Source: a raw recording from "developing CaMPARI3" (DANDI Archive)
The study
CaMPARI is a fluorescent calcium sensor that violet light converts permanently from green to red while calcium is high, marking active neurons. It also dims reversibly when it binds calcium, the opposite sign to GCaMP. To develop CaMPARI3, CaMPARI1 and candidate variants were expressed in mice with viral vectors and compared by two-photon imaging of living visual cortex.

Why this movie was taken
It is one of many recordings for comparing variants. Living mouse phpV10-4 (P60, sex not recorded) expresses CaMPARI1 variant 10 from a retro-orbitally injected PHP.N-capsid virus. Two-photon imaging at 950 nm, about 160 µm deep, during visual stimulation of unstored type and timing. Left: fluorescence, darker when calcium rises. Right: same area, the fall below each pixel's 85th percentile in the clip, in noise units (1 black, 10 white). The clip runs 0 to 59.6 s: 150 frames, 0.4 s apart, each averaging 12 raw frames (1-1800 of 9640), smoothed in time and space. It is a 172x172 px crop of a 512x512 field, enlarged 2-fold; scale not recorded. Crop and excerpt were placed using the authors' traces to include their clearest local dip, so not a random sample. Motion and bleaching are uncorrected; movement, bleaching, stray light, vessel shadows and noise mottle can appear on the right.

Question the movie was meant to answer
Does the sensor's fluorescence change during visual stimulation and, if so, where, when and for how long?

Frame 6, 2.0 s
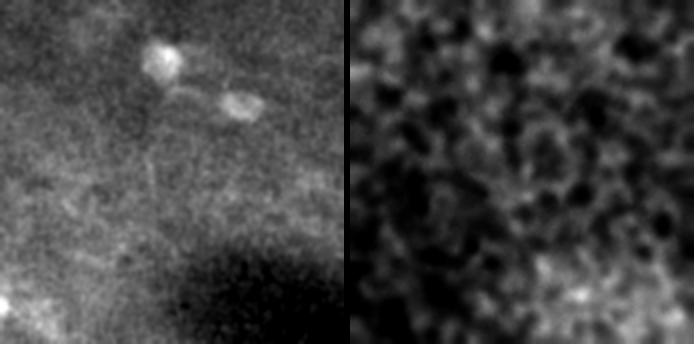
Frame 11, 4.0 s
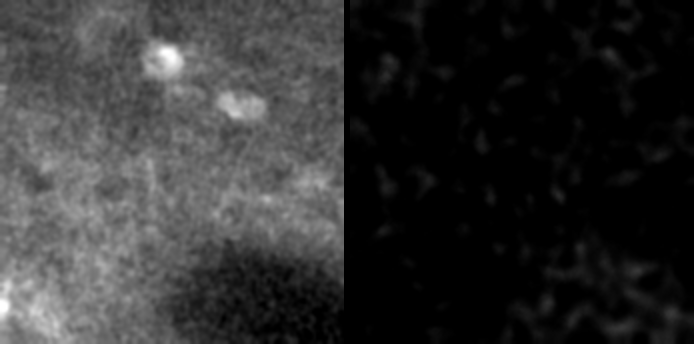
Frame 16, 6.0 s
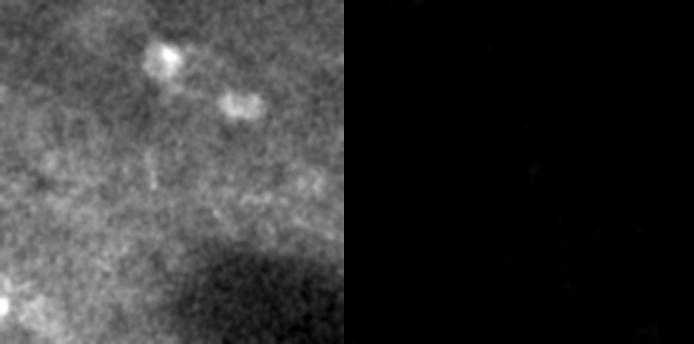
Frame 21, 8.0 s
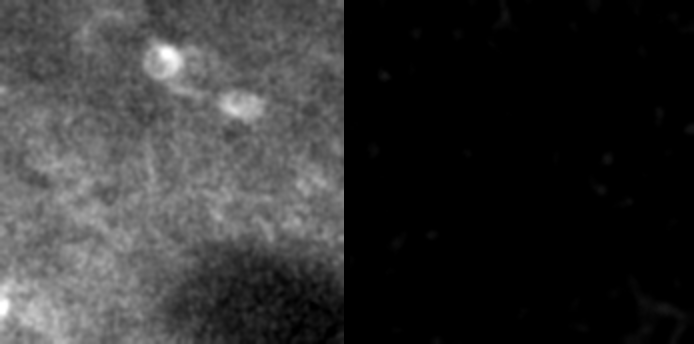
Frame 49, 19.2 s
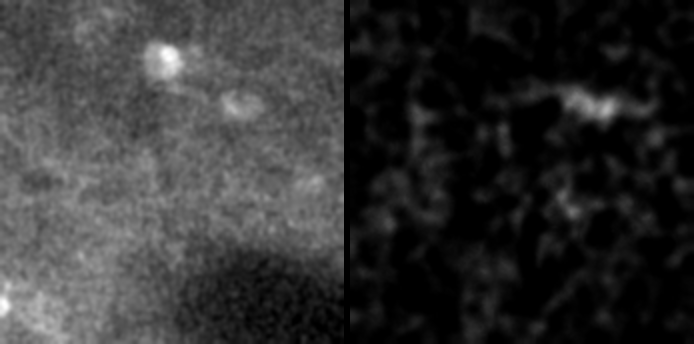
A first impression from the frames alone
Background dip mottle seems to wax and wane about every 8 s, possibly carrying the lost stimulus timing. Seen: in the sampled frames the field-wide mottle is high near 2, 18-19, 27, 34-36, 42, 50 and 58 s, with a very weak rise near 10 s. It is low near 5-7, 13-15, 21-22, 29-31, 37-39, 46-48 and 52-56 s. The notes treated these rises one at a time and found the presumed vessel following the same course at 44-49 s. Inference: a repeating additive light change, such as a stimulus screen alternating between two states, would produce this in sensor-free blood as well as tissue. The background gives 9640 raw frames at about 33 ms, roughly 321 s, which is close to forty 8 s cycles. From memory, and needing verification, drifting-grating protocols with about 4 s blank and 4 s stimulus over eight directions and five repeats have been used for testing calcium sensors, and would last 320 s. If so, the vessel trace could restore the stimulus times needed for this question. Slow vasomotion, whose known frequency is near 0.1 Hz, is a serious alternative, as are rhythmic movement and chance in unevenly sampled frames.

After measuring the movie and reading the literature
Stray screen light may reveal lost stimulus timing
In two recordings from one mouse the whole picture, including a dark, apparently sensor-free patch, brightens and dims every 8 seconds in step with the start of recording, most likely because light from the visual-stimulus screen leaks into the microscope, so the unstored stimulus times could perhaps be recovered to within about a second.

Does the tissue itself pulse every 8 seconds, or does something outside it? What cannot be tested comes first: only 60 s of each 321 s recording was supplied, with no stimulus log and no dark control, so the source of the light is inferred.

The rhythm is real. After the opening seconds every region peaks at 7.9-8.0 s. The field is dim for about 0-4 s and bright for 4-8 s of each cycle, in 6 of 6 cycles here and 6 of 6 in a second recording of the same mouse. It is small, about 0.7%. Averaging and the chosen excerpt did not make it: it is in the left panel, and another mouse's clip processed the same way from the same raw frame lacks it.

The key is how it depends on brightness. A change in the sensor, or blood shadowing it, should scale with fluorescence, as bleaching does. In the main movie dark pixels swing 0.81 times as much as bright ones (0.61-1.02), against 0.52 for bleaching; in the second, 1.09 (0.93-1.26) against 0.73. The test can find the other outcome: one variant-15 mouse gives 0.43 against 0.62. The swing persists deep in the dark patch, whose area does not change at 8 s. So it is mostly an added offset.

It also keeps the recording's clock. The two recordings have edges near the same multiples of 4 s from their own first raw frames and correlate at 0.83, which free-running vasomotion would not do. Movement is a poor match.

The likely source is the display (about 80%). An earlier CaMPARI study, PMC9871923, used eight directions of 4 s grating and 4 or 8 s gray, five times, on a filtered LCD. With 4 s of gray that is 320 s; the file holds about 321 s. An electronic offset would look alike.

Against this: the first step near 4 s is 4-5 times too large; falls are slower than rises in the main movie, though not in the second; a small extra neuropil dip suggests some tissue response; and neither bright cell follows the cycle. None of four other mice shows the same form: two have no clear rhythm, one is weak and irregular, one is opposite in sign. The claim is therefore about one mouse.

The record is silent about timing, and no CaMPARI3 paper was found. Monitor light entering detectors is a known nuisance. The finding is an artefact, but a useful one: it adds false whole-field dips and could let someone with the full recordings restore this mouse's stimulus clock.

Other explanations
1. Stimulus-locked neuropil calcium, with the dark patch showing out-of-focus light (about 10% as main cause). For: same clock; neuropil minus vessel keeps an extra dip of about 0.9 units at 2-3 s (sem 0.34), and the main-movie ratio is compatible with a partly proportional swing, so some may be added on top. Against: should scale with fluorescence like bleaching; it does not in either recording.
2. Stimulus-locked blood-volume shadowing (about 5%). For: gratings lower GFP signal in two-photon imaging. Against: also proportional; no vessel-area change.
3. Free-running vasomotion (<2%). Against: same phase from acquisition start in 2 of 2 recordings.
4. Brain movement (about 2%). Against: weak 8 s component. A correlation of -0.5 between sideways shift and field brightness in the main movie goes against me, but the shifts are <0.1 px (s.d. 0.07) and -0.36 in the second.
5. Detector or electronic offset locked to the stimulus computer (few per cent). Also additive, not separable from light here; it would give the same timing.
6. Display processing or chance (<1%). Seen in the left panel too; rec_15978892 starts at the same raw frame and shows none (0.04-0.08%).

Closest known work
Nearest: PMC9871923 (opened, passages): CaMPARI1 v CaMPARI2, mouse V1; 8-direction gratings, 4 s on and 4 or 8 s gray, 5 cycles, blue-filtered LCD. Same: indicator family, likely stimulus, leakage recognised. Left as new: the leak seen in data, and its use to find stimulus times; neither appears in the passages read.
PMC10570384 (opened, passages): 4 s grating + 4 s gray for jGCaMP7s at 30 Hz; LCD with blue plexiglass 'to minimize contamination into the recording channels'. Same: 8 s cycle and named contamination. Differs: not measured in the passages read.
PMC6202339 (opened, passages): CaMPARI2 at 950 nm, 4 s grating + 8 s blank; a 12 s cycle, so no match.
PMC10213453 (opened, passages): blackout cloth to keep monitor light out of the PMTs; same artefact, prevented.
PMC12119086 (opened, passages): gratings lower GFP signal by blood shadowing; projector gated to scan turnaround against stray light. Basis for rival 2.
PMC7899518 (not opened, abstract opening only): real-time subtraction of stray light in multiphoton imaging. PMC9041195 (not opened): interleaving LED light and detection to avoid crosstalk.

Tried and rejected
- Vessel-width rhythm: none at 8 s (r2 0.008).
- Movement or focus rhythm: weak.
- 12 s cycle from PMC6202339: best square period is 8.1 s in the main movie, 8.15 s in its sister.
- Any-frequency surrogate test on the vessel alone: only p = 0.03, so the claim rests on the pre-stated 8 s period, the second recording and the brightness test.
- Cell responses on the recovered phase: not locked. After vessel subtraction, bright minus dim half is -3.5 +/- 1.9 units (cell 1) and +4.8 +/- 5.3 (cell 2), signs mixed over 6 cycles. Averaging cells on this phase did not reveal a stimulus response.
- My first statement that falls are generally slow: narrowed; true in the main movie (1.46 s), not in the second (0.88 s).
- rec_15978715: swing ratio undetermined (-1.9 to 1.3), so not counted either way.
- Two scripts failed on errors and were rerun (a check gave the main movie before stopping).
- Full-length spectrum: not testable.

